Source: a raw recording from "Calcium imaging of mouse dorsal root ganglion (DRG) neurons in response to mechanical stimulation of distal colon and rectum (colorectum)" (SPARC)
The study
The authors remove mouse colorectum with its spinal nerves and dorsal root ganglia (T12 to S1) still attached, stimulate the colorectum mechanically and chemically, and image which ganglion neurons respond and where they lie. VGLUT2 sensory neurons express the calcium indicator GCaMP6f (brighter when calcium rises).

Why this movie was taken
It is one of many recordings collected to map colorectal neurons across ganglia. It shows a live T13 ganglion from a 14.8-week female, saline group. The stimulus, read from the file name, is probably graded distension (steps from 15 to 60 mmHg); onset times are not recorded. Only a small share of a ganglion's neurons serve the colon. Top: widefield fluorescence, reduced in size. Bottom: the same field, aligned, showing each spot's rise over baseline relative to its surroundings (black none, white 4%), lightly smoothed in space and time. The bottom panel hides whole-field changes; focus shifts, movement or debris can light it up, and rings or crescents are probably dust. There are 175 frames, one kept in 12, over about 35 s (timed from this mouse's other recordings), so brief events can be missed. Scale unknown.

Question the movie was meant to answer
Do any neurons in this ganglion change their calcium signal during the recording, and if so which, when and for how long?

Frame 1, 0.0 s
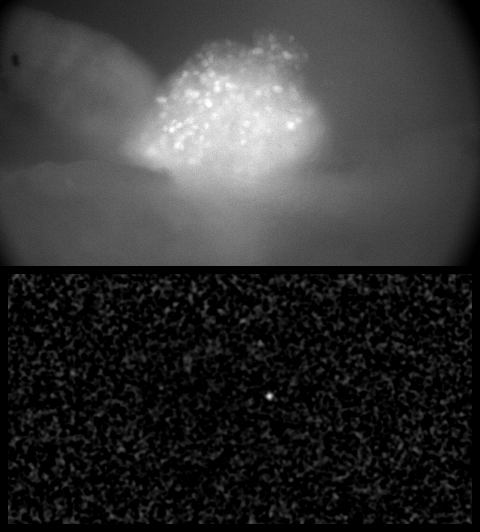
The T13 dorsal root ganglion packs together the cell bodies of sensory neurons, each sending one axon branch to the periphery and the other to the spinal cord. Here VGLUT2 neurons carry GCaMP6f, and the many bright somata crowded over the dome, including a looser cluster at its outer margin, are the cells in focus; deeper neurons and overlapping fluorescence probably supply the diffuse glow. Resting brightness mainly reflects indicator level, depth and basal calcium, so a bright soma is not necessarily firing.

In colonic afferents, stretch of the gut wall opens mechanosensitive channels in the endings. Spikes travel to the ganglion, where they can invade the soma and open voltage-gated calcium channels; GCaMP6f then brightens quickly and fades over a fraction of a second or longer. Graded distension would probably test which few neurons respond and at what pressure.

Most of the ganglion is quiet now, but one compact, soma-sized spot inside it is already above baseline. It is probably a single neuron with raised calcium, either spontaneously active or already driven, since stimulus onset is unknown. A much fainter spot nearer the outer margin barely exceeds noise. Whether the strong signal decays or recurs will help separate neuronal activity from a fixed baseline offset.

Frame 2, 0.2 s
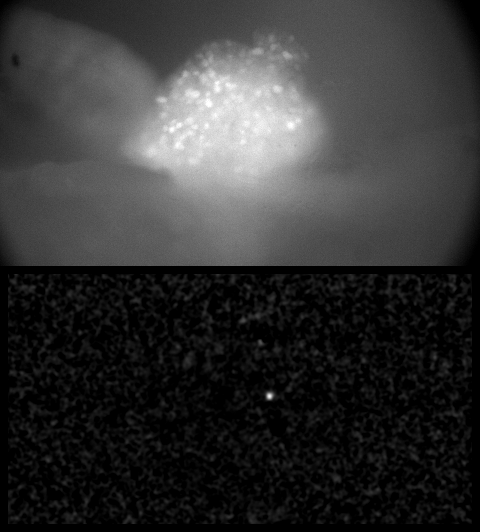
The same single neuron still holds its calcium above baseline, while the rest of the ganglion stays quiet. Its soma-sized signal is as strong as before or marginally stronger, and it has not spread to neighbouring cells. A brief calcium transient from one or a few spikes could still look like this after 0.2 s, because GCaMP6f in ganglion somata usually takes 1–2 s to return to baseline in this kind of preparation (PMC6513768), and smoothing in time also links the two frames. Continued firing would be another explanation, so duration cannot be judged yet.

The fainter spot nearer the outer margin stays in place as the surrounding noise falls, which makes it a little more credible as a weakly active or out-of-focus neuron. Still fainter patches by the outer cluster are too close to noise to call, and slight tissue movement at that bright edge could produce them. Nothing here suggests that a distension step has begun recruiting further neurons.

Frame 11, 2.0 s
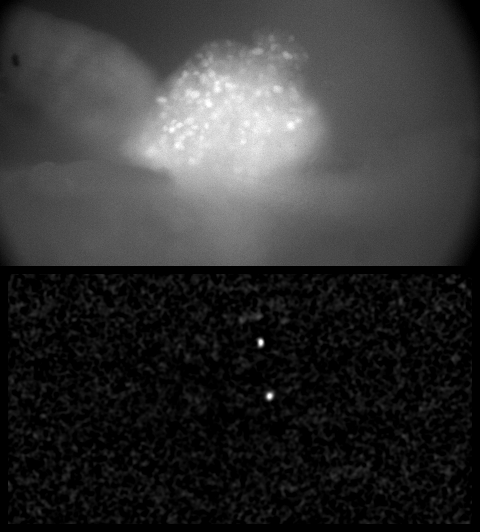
A second neuron, the faint spot nearer the outer margin, is now clearly active, so the earlier impression that no further cell was being recruited no longer holds. Its fluorescence climbs in steps rather than smoothly, from about 3% above its resting level at 0.2 s to 7% at 0.6 s and 9% at 1.4 s, with small dips between. In a similar preparation a single spike usually adds more than 3% and takes 1–2 s to clear (PMC6513768), so each step could be one spike or a short volley whose calcium adds to what the last one left.

The first neuron does not decay but gains slightly over the whole 2 s. That argues against one brief transient and favours continued firing, although slow calcium clearance or a fixed baseline offset remains possible.

The rise in one cell while its surroundings stay dark fits selective activation better than movement. A distension step could be driving it, but spontaneous firing would look the same. The patches at the outer cluster remain faint.

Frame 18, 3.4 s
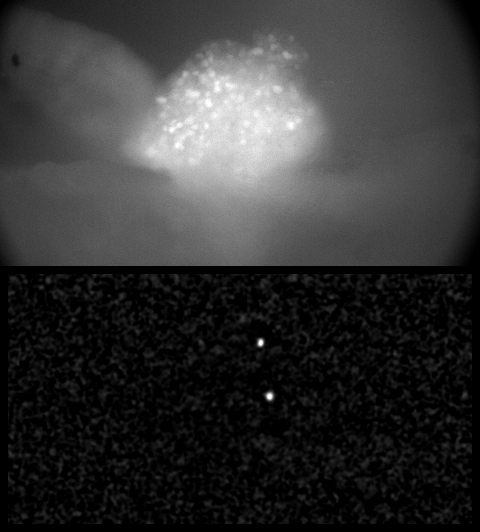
Both active neurons keep their somatic calcium high, and a third cell has just begun to join them. The inner one has now been elevated for 3.4 s and looks slightly stronger at the end, while the outer one has held its plateau for about 2 s. GCaMP6f would normally fall visibly within that time after a single spike, so ongoing firing, with calcium entry roughly balancing extrusion and buffering, is the likeliest cause. The outer cell's plateau carries small peaks at about 2.2 and 3.0 s, as repeated spikes or short volleys would give. Steady distension of the endings could sustain this, as could spontaneous discharge.

Between them a small soma brightens by nearly 3% from 3.2 to 3.4 s in the direct fluorescence. The relative-rise view still hides it, because the baseline used for this cell lies above its opening level.

Beside the inner neuron, toward the ganglion's flank, a broad, faint soma rises by about 3% at 2.2–2.4 s and is nearly gone by 2.8 s. The tissue hardly moves meanwhile, so a brief transient from one or a few spikes is likelier than movement.

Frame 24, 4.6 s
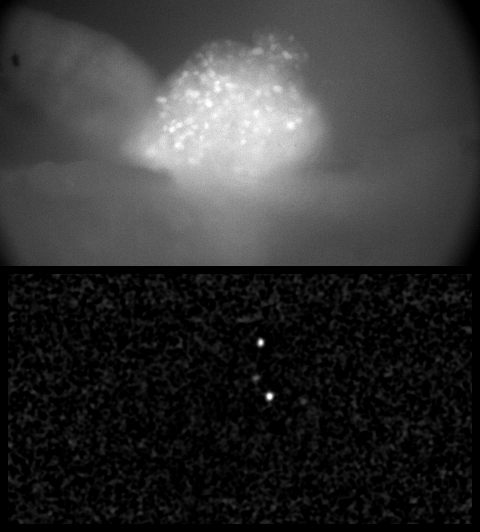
A third neuron is now clearly loading calcium. The small soma between the two active cells brightens from about 3% above its opening level at 3.4 s to 7% by 4.0 s and holds near 7.5% at 4.6 s. The relative-rise view shows only the top of this rise, from about 4.2 s, because its baseline for this cell is high. In a similar preparation single spikes usually give somewhat over 3% (PMC6513768), so a rise of this size within a second probably sums several spikes. If distension is under way, this could be an afferent with a higher threshold or slower recruitment.

The two established neurons hold their plateaus, which further favours sustained firing or a raised offset over isolated transients.

The flank soma brightens again by about 3% at 3.6 s, fades by 4.2 s and starts to return at 4.6 s. A cell firing in short bursts explains this better than rhythmic movement, since the tissue hardly shifts. The streak at the outer cluster is elongated rather than soma-shaped, which suits edge effects better than one active cell.

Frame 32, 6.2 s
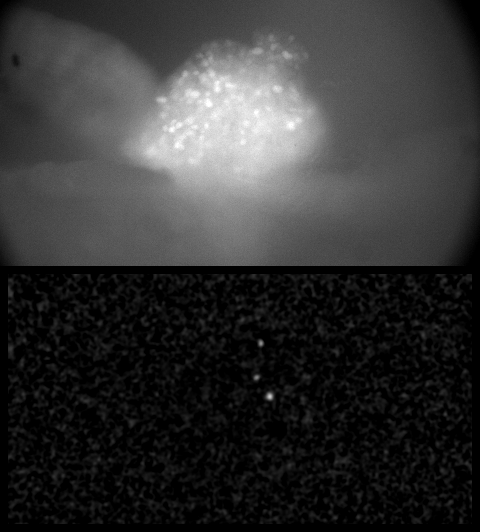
The two long-active neurons are now losing somatic calcium, probably because their firing has slowed or stopped and extrusion and buffering outpace entry. The outer cell holds its plateau until about 5.4 s, then falls to roughly half by 6.2 s; the inner one dims more gradually, from about 7.5% to 4.5% above its later resting level. Its decline weakens the case for a fixed baseline offset. A shared fall could mean easing wall stretch or adaptation of the endings.

The third neuron stays active throughout. Its signal dips only modestly, from about 7.5% to 6% around 5.2–5.4 s, although the relative-rise view makes this look like a return to noise, and it then climbs to about 8.5% by 6.0–6.2 s. A brief slowing of its spikes fits, and its rise while the others fall argues against one common drift.

The flank patch becomes a rounded, soma-sized spot, peaks near 5.0–5.2 s and is nearly gone by 6.2 s. With almost no tissue movement, this is its third brief transient, as a sparsely bursting neuron would produce.

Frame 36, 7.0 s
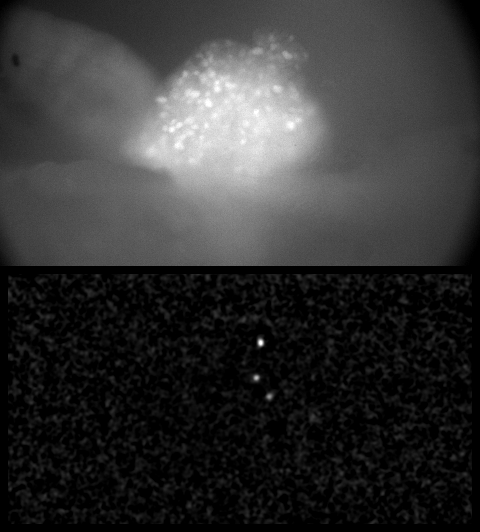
The three neurons now follow separate calcium courses, so each is probably firing on its own schedule. The outer cell reaches its low point at about 6.4 s, then recovers quickly and is at or near the display ceiling by 6.8–7.0 s. This recovery from about 2.5% to 8% takes about 0.5 s and suggests a fresh volley of spikes with calcium entering faster than the soma can clear it. The third neuron keeps strengthening more gently, to about 9%, and has been above its opening level since about 3.2 s, so it is a convincing active cell.

The inner neuron continues its slow fall to roughly half its earlier signal, as expected if firing has slowed and pumps and buffers are removing the calcium.

This divergence weakens my earlier suggestion that easing wall stretch lowered both long-active cells together. Endings with different adaptation or thresholds could behave this way under one distension, as could independent spontaneous firing. The flank soma has returned to baseline.

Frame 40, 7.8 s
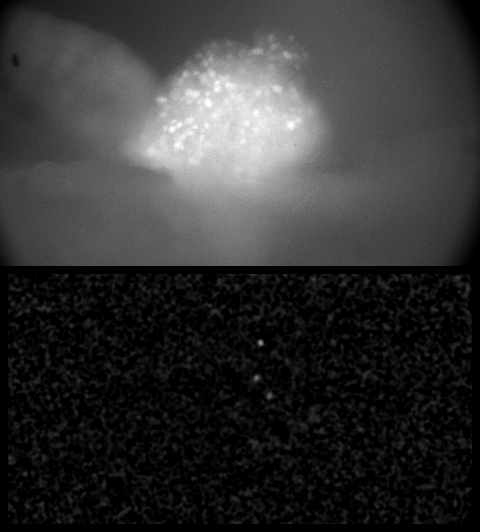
All three active neurons are now losing calcium, probably because their spiking has slowed and extrusion and buffering are outpacing entry. The outer cell stays bright to 7.2 s, then drops to about 60% of the display range by 7.6 s and levels off rather than returning to baseline. Its second rise was therefore a burst lasting roughly a second, unlike its earlier plateau of several seconds; the leftover signal could be slow clearance or sparser firing.

The third neuron only slips modestly, from about 9% to 8% above its opening level, while the inner one, once the strongest, is now the weakest of the three after a slow decline since about 5.0 s. A simultaneous fall reopens the possibility of a shared cause, such as easing wall stretch, but the different rates and starting times still favour mostly independent firing.

The flank soma is silent. A faint, diffuse glow beside it is broader than a cell and lies a little apart, so it is no new burst. No new neuron is recruited.

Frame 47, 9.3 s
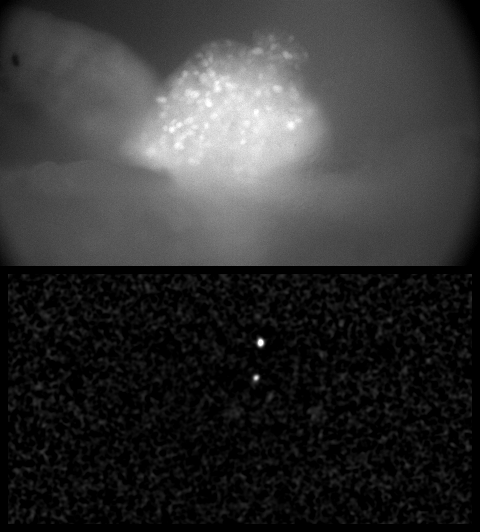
Two of the three active neurons are loading calcium again while the inner one returns almost to baseline, so the possible shared fall at 7.8 s did not last and a common drift now looks unlikely. The outer cell climbs from about 8.0 s, reaches the display ceiling by 8.2–8.4 s, and stays there for roughly a second. It reaches about 11% above rest, more than in the earlier one-second burst, which suggests a larger calcium load from a denser or longer spike train. The third neuron strengthens more slowly to its brightest level yet, as expected if repeated spikes add calcium slightly faster than the soma clears it.

The inner neuron is barely above noise by 9.1–9.3 s. This gradual loss rules out a fixed offset as the main source of its signal, and fits firing that has adapted or stopped. A distension step could drive two endings while a third adapts, but unsynchronised spontaneous firing remains possible.

The flank soma stays silent; only diffuse glow, broader than a cell, remains near it.

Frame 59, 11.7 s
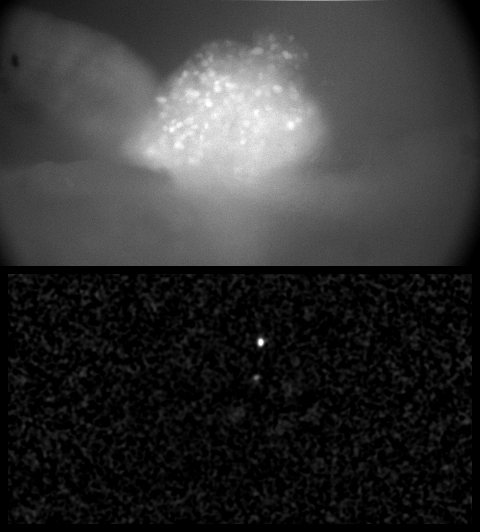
The outer neuron is firing in repeated bursts. Its calcium stays at the display ceiling until about 10.1 s, so its last burst ran closer to two seconds than the one I gave it. It then falls to less than half by 11.3–11.5 s without reaching baseline and jumps back by 11.7 s. A slow loss with a fast rebound fits a pause in spiking, during which pumps and buffers clear calcium, followed by a new volley. The uneven gaps between bursts argue against a strict pacemaker.

The third neuron loses only about a quarter of its rise, from roughly 9.5% to 7% between 9.3 and 11.3 s, so its firing has probably thinned rather than stopped. The two cells have now broadly risen and fallen together twice, so a shared influence, such as changing wall tension, deserves more weight than I gave it at 9.3 s. Their different timing still points to at least partly separate firing.

A larger soma toward the lower flank gains about 2% by 9.5 s, sags near 11.2 s, then steps to over 3% at 11.7 s while its neighbours stay flat, so it may be a further neuron. The inner neuron is almost at baseline.

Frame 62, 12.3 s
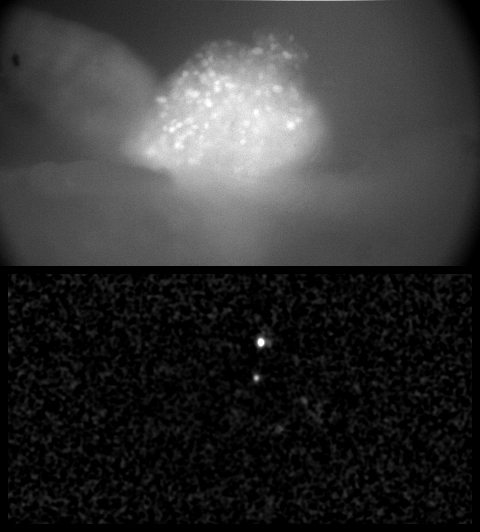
The outer neuron is sustaining its new burst and the third neuron has joined it. The outer soma stays at the display ceiling throughout and reaches about 12% above rest, so spikes are probably adding calcium as fast as pumps and buffers remove it, or faster. The third cell strengthens in small steps and regains about 9.5% by 12.3 s. Its slight lift just before 11.7 s was therefore probably the start of this response.

This is the third broadly shared rise, with the outer cell again reaching a higher level. A common drive, such as wall tension reaching two endings of different sensitivity, becomes more plausible. Refocusing seems less likely, since most other bright somata do not change.

The lower-flank soma holds its new level of about 3%, which favours a real, sustained calcium rise over noise. The flank soma that burst near 5 s starts to brighten again at 12.1–12.3 s.

A faint shoulder beside the outer neuron grows from 11.9 s. It could be a weakly active neighbour, but scattered light would look similar. The inner neuron remains near baseline.

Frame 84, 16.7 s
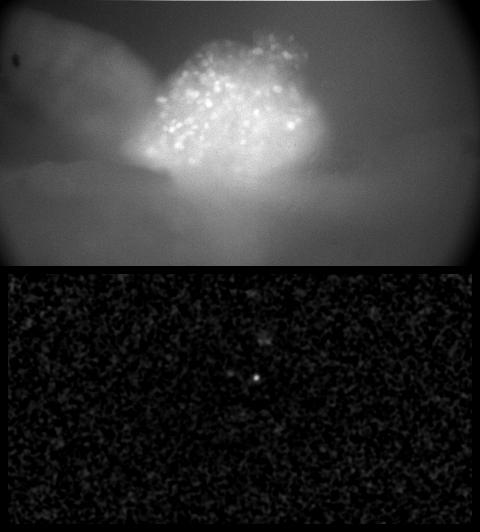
The outer and third neurons now separate. The outer soma holds its calcium at the display ceiling until about 14 s, so this burst lasted about two and a half seconds. It loses most of it between 14 and 15 s and is close to baseline by 16.7 s, lower than in any earlier pause, so its spiking has probably stopped long enough for pumps and buffers to clear the load. Over the same period the third neuron keeps gaining calcium, reaches its strongest level yet around 15 s, and is only slightly down at 16.7 s.

These opposite courses weaken the single shared drive I favoured at 12.3 s and make refocusing an unlikely explanation. Two endings could still adapt differently to one distension, or both cells could be firing spontaneously.

The flank soma that burst near 5 s fires one more brief transient, peaking near 3% at 12.5 s and gone by about 13.3 s. The lower-flank soma stays about 3% above its opening level, as sustained firing or very slow clearance would leave it.

The shoulder beside the outer neuron outlasts that cell's fall, so scattered light from it is unlikely; a weakly active or out-of-focus neighbour fits better.

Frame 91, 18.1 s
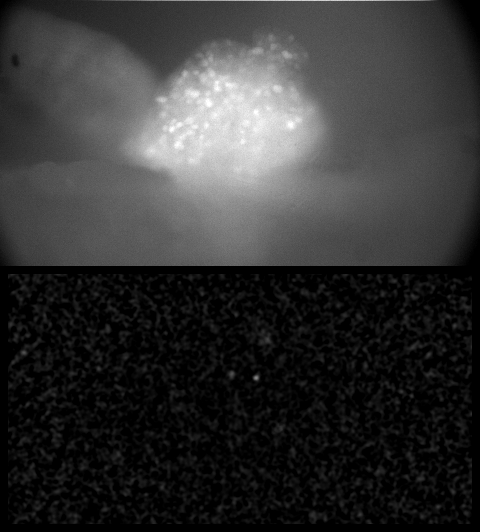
The third neuron is losing calcium slowly, probably because its firing has thinned. Its soma stays compact and dims gradually, from about 9% to 8% above its opening level by 18.1 s, and remains the strongest signal in the ganglion. GCaMP6f in ganglion somata usually recovers within 1–2 s of a spike (PMC6513768), so a decline this slow suggests continuing sparse spikes or unusually slow clearance of a large load.

A neighbouring soma in the ganglion's interior may be starting to respond. Its faint signal weakens by 17.3 s, then returns by 17.7 s and becomes more compact through 18.1 s, about 2% above rest. It lies on the side of the third neuron away from the flank, so it is neither the inner neuron nor the intermittent flank cell but a further cell. Its rise while the third neuron falls argues against one shared focus shift.

The outer neuron stays quiet, leaving a weak, diffuse patch where it and its shoulder lie. This pause is already longer than those between its earlier bursts, so its drive may have adapted or eased, though spontaneous bursting could also lapse this way.

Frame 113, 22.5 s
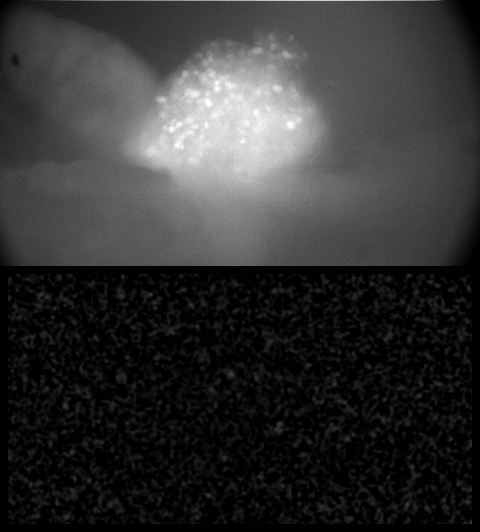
The ganglion is quietening as its last strongly active cell, the third neuron, slowly loses calcium. Its soma dims from about 8% at 18.1 s to about 5% at 21.5–22.3 s, still well above its opening level, although in the relative-rise view it is already lost in noise by about 21 s. A decline spread over several seconds is slower than the 1–2 s recovery usual in ganglion somata (PMC6513768), so spiking has probably thinned progressively; slow clearance of a large load is also possible. At 22.5 s the cell ticks up again slightly. The outer neuron fires no new burst: only a weak, diffuse patch lingers near it.

The neighbouring interior soma I thought might be starting to respond at 18.1 s does not build up: it holds weakly to about 20.5 s, fades near 21.7 s and is barely back at 22.5 s. The other faint spot is the lower-flank soma, not the inner neuron. It stays 2–3% above its opening level, dipping only slightly near 21.3 s. Sparse spiking is possible, but their shared dip could also be slight movement.

Eased distension, adapted endings or a lapse in spontaneous firing would each leave the ganglion this quiet.

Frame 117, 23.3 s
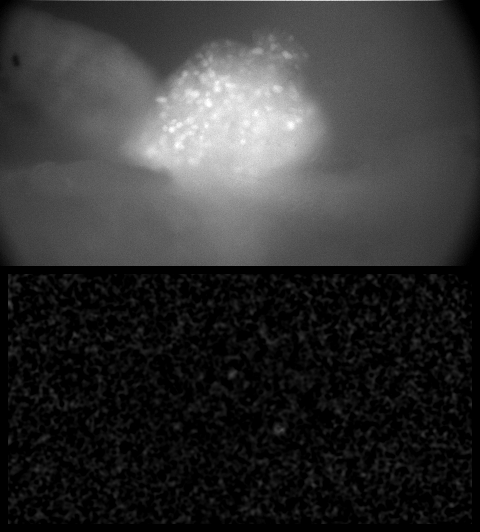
The ganglion stays fairly quiet, though the third neuron makes one small rebound. Its soma gains nearly 2% at 22.5–22.9 s, to about 7% above its opening level, then slips back by 23.3–23.5 s. A step followed by decay within a second fits one or a few spikes, though slight movement cannot be fully excluded for a change this small. The outer neuron shows no rebound, so no renewed broad distension response or spontaneous burst is evident.

Two other somata hold a slight calcium rise, so any firing in them is probably sparse. One faint, soma-sized spot in the interior keeps its place through the whole 0.8 s with no steady climb. A second, toward the lower flank, is weak until 22.9 s, then looks rounder and slightly stronger at 23.1–23.3 s. They are the two spots that were barely back at 22.5 s, and their persistence makes pure noise unlikely.

The second spot could be a neuron beginning to load calcium from a few spikes, but the gain is little more than frame-to-frame flicker. Its ring-like shape could be cytoplasm around a nucleus that largely excludes GCaMP6f, though dust or slight movement could also produce it.

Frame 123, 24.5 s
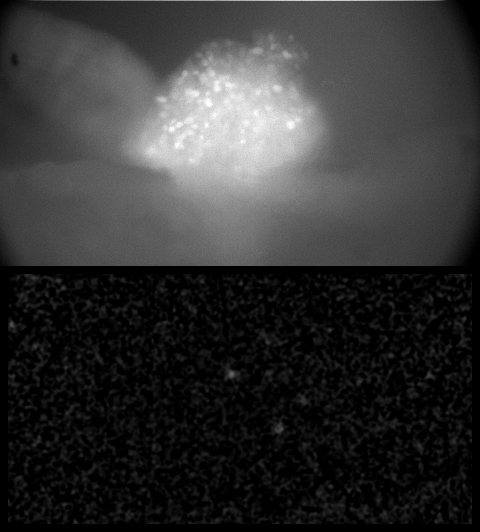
Two neurons keep a slight calcium rise and one may be starting to load more, but the ganglion as a whole stays near rest. The interior soma dims a little around 23.9 s, then becomes brighter and more compact by 24.3–24.5 s. A few added spikes would fit, with calcium entry just exceeding clearance, though the gain is small and needs to continue before it counts as a new response.

The lower-flank soma holds roughly the same weak level for the whole 1.2 s, so the small gain I noted at 23.3 s was not the start of a ramp. Its ring-like look has mostly filled in, so that shape was probably noise and says little about its nucleus or dust. Sparse steady firing or a slight focus offset could each sustain it.

A fainter spot nearer the flank emerges at 24.3–24.5 s, too weak to call. The outer and third neurons show no clear rebound, so their earlier drive has not visibly returned.

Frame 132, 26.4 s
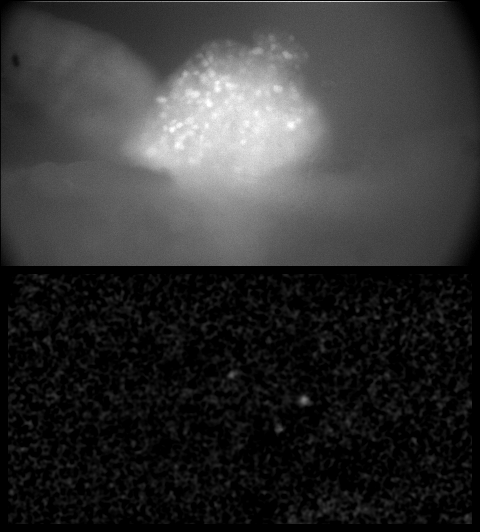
Two neurons are now loading calcium, ending the quiet spell that began around 20 s. The faint flank spot I could not call at 24.5 s was the beginning of one: its soma becomes distinct by 25.1 s, strengthens by 25.3 s, dips slightly at 25.7 s, then is strongest at 26.1 s and only a little weaker at 26.4 s. Stepwise gain over more than a second suggests several spikes or short volleys. It lies exactly where the intermittent flank cell burst near 2.4, 3.6, 5 and 12.5 s, so it is almost certainly that neuron returning.

The third neuron, whose calcium had fallen to about 2.6% above its opening level, jumps to about 6.5% at 25.7–25.9 s and then begins to sink. A fast step of nearly 4% with slower decay fits one or a few spikes.

The interior soma's small rise does not develop: it holds until 25.3 s, falls by about half at 25.7 s and recovers only partly, though small tissue shifts at that moment may exaggerate the dip. The lower-flank soma stays faint. A renewed distension step could recruit these afferents, but spontaneous firing would look the same.

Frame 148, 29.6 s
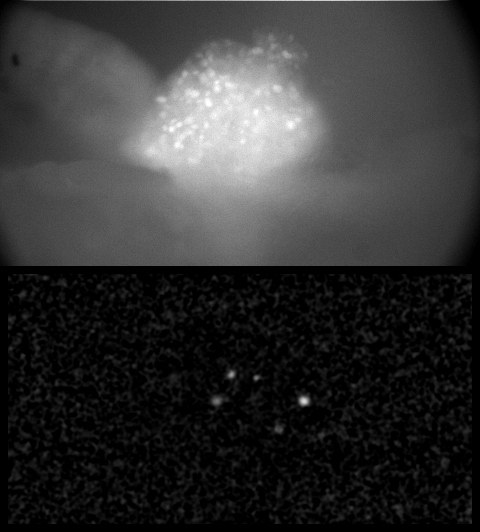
Several neurons are now loading calcium together, the broadest recruitment since the ganglion fell quiet around 20 s. The flank neuron leads: it peaks near 27.0, 27.7 and 28.7 s, with partial dips between, and is strongest at 29.6 s. Such waxing and waning fits repeated spike volleys, with partial clearance between them. The interior soma gains more gradually, so its rise, which I said at 26.4 s did not develop, was only delayed. Another soma nearby emerges at 27.0 s, climbs to a clear signal by about 29.0 s and holds it, as a steady train of spikes would.

The small, compact spot at 29.6 s lies exactly on the third neuron. That cell keeps sinking to about 2% above its opening level by 29.0 s, then jumps to about 8% by 29.6 s, so it has probably fired a fresh volley. The lower-flank soma stays weak.

Staggered onsets and different courses suit a distension step reaching endings of different sensitivity, though overlapping spontaneous firing is possible. The tissue shifts slightly and repeatedly until about 29.4 s, which could contribute to the gradual rises, but hardly to the flank cell's fluctuations.

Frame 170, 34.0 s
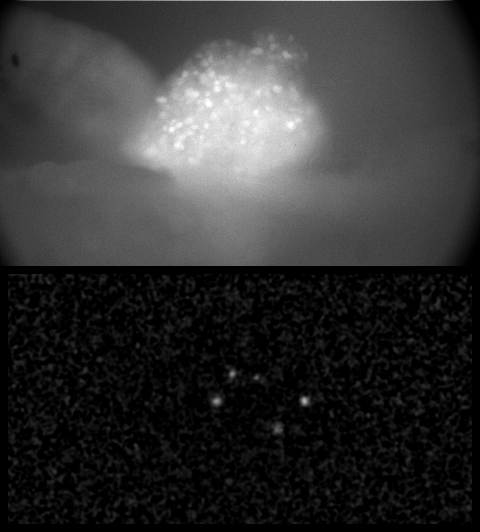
The flank neuron fires its strongest bursts so far and then begins to clear its calcium. Its soma reaches the display ceiling with a widened core at 30.4 s, about 10% above rest, slips by 31.8 s, peaks again at 32.4–32.6 s and falls clearly by 34.0 s. Renewed volleys with incomplete clearance between them would produce this, and the late drop probably marks thinning spikes. It has now been active for over 9 s.

The third neuron, the compact spot of 29.6 s, stays active: it is clearest at 30.4–31.0 s, about 9–9.5% above its opening level, and then holds near 7–8% with small peaks at about 32.4 and 33.8 s. That is a renewed, sustained response almost as large as its first, although the relative-rise view makes it look weak.

The two neurons on the opposite side stay active, one weaker through 30.4–31.8 s, the other dipping at 32.6 s and strongest at 33.8–34.0 s as the flank cell falls. These opposing courses argue against refocusing. The lower-flank soma gains only slightly around 32.6 s. Distension could hold several afferents active together, but without a stimulus record, spontaneous firing remains possible.

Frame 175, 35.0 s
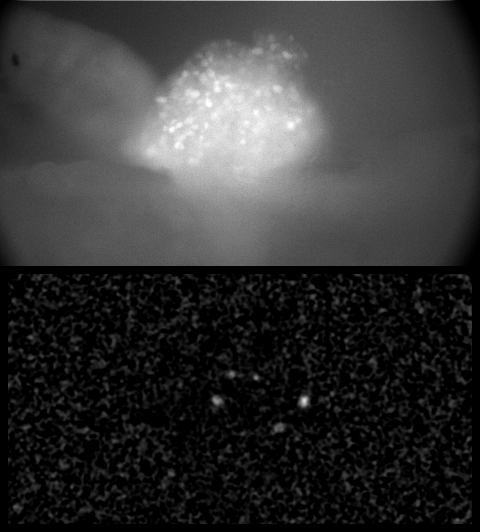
The flank neuron fires again as the recording ends, so the fall I read at 34.0 s was only a pause. Its somatic calcium keeps dropping to about 34.4 s, turns up by 34.6 s and is clearly stronger at 34.8–35.0 s. A decline followed by a rebound within 0.6 s fits clearance during a lull, then a new volley. The third neuron also dips slightly and recovers, by 34.8 s. The two cells on the opposite side do not follow: one holds roughly steady and the other weakens, which argues against refocusing. The lower-flank soma stays broad and steady. Noise is higher in the last frame, probably because temporal smoothing has fewer frames there, but the rebound starts earlier.

Over the recording, neurons were active for seconds in two overlapping episodes, about 0–20 s and from 25 s to the end. The lull between was only partial, since the third and lower-flank somata stayed above their opening levels. The flank and third neurons took part in both. Different endings responding to separate distension steps could produce this, but without stimulus times spontaneous bursting remains possible.

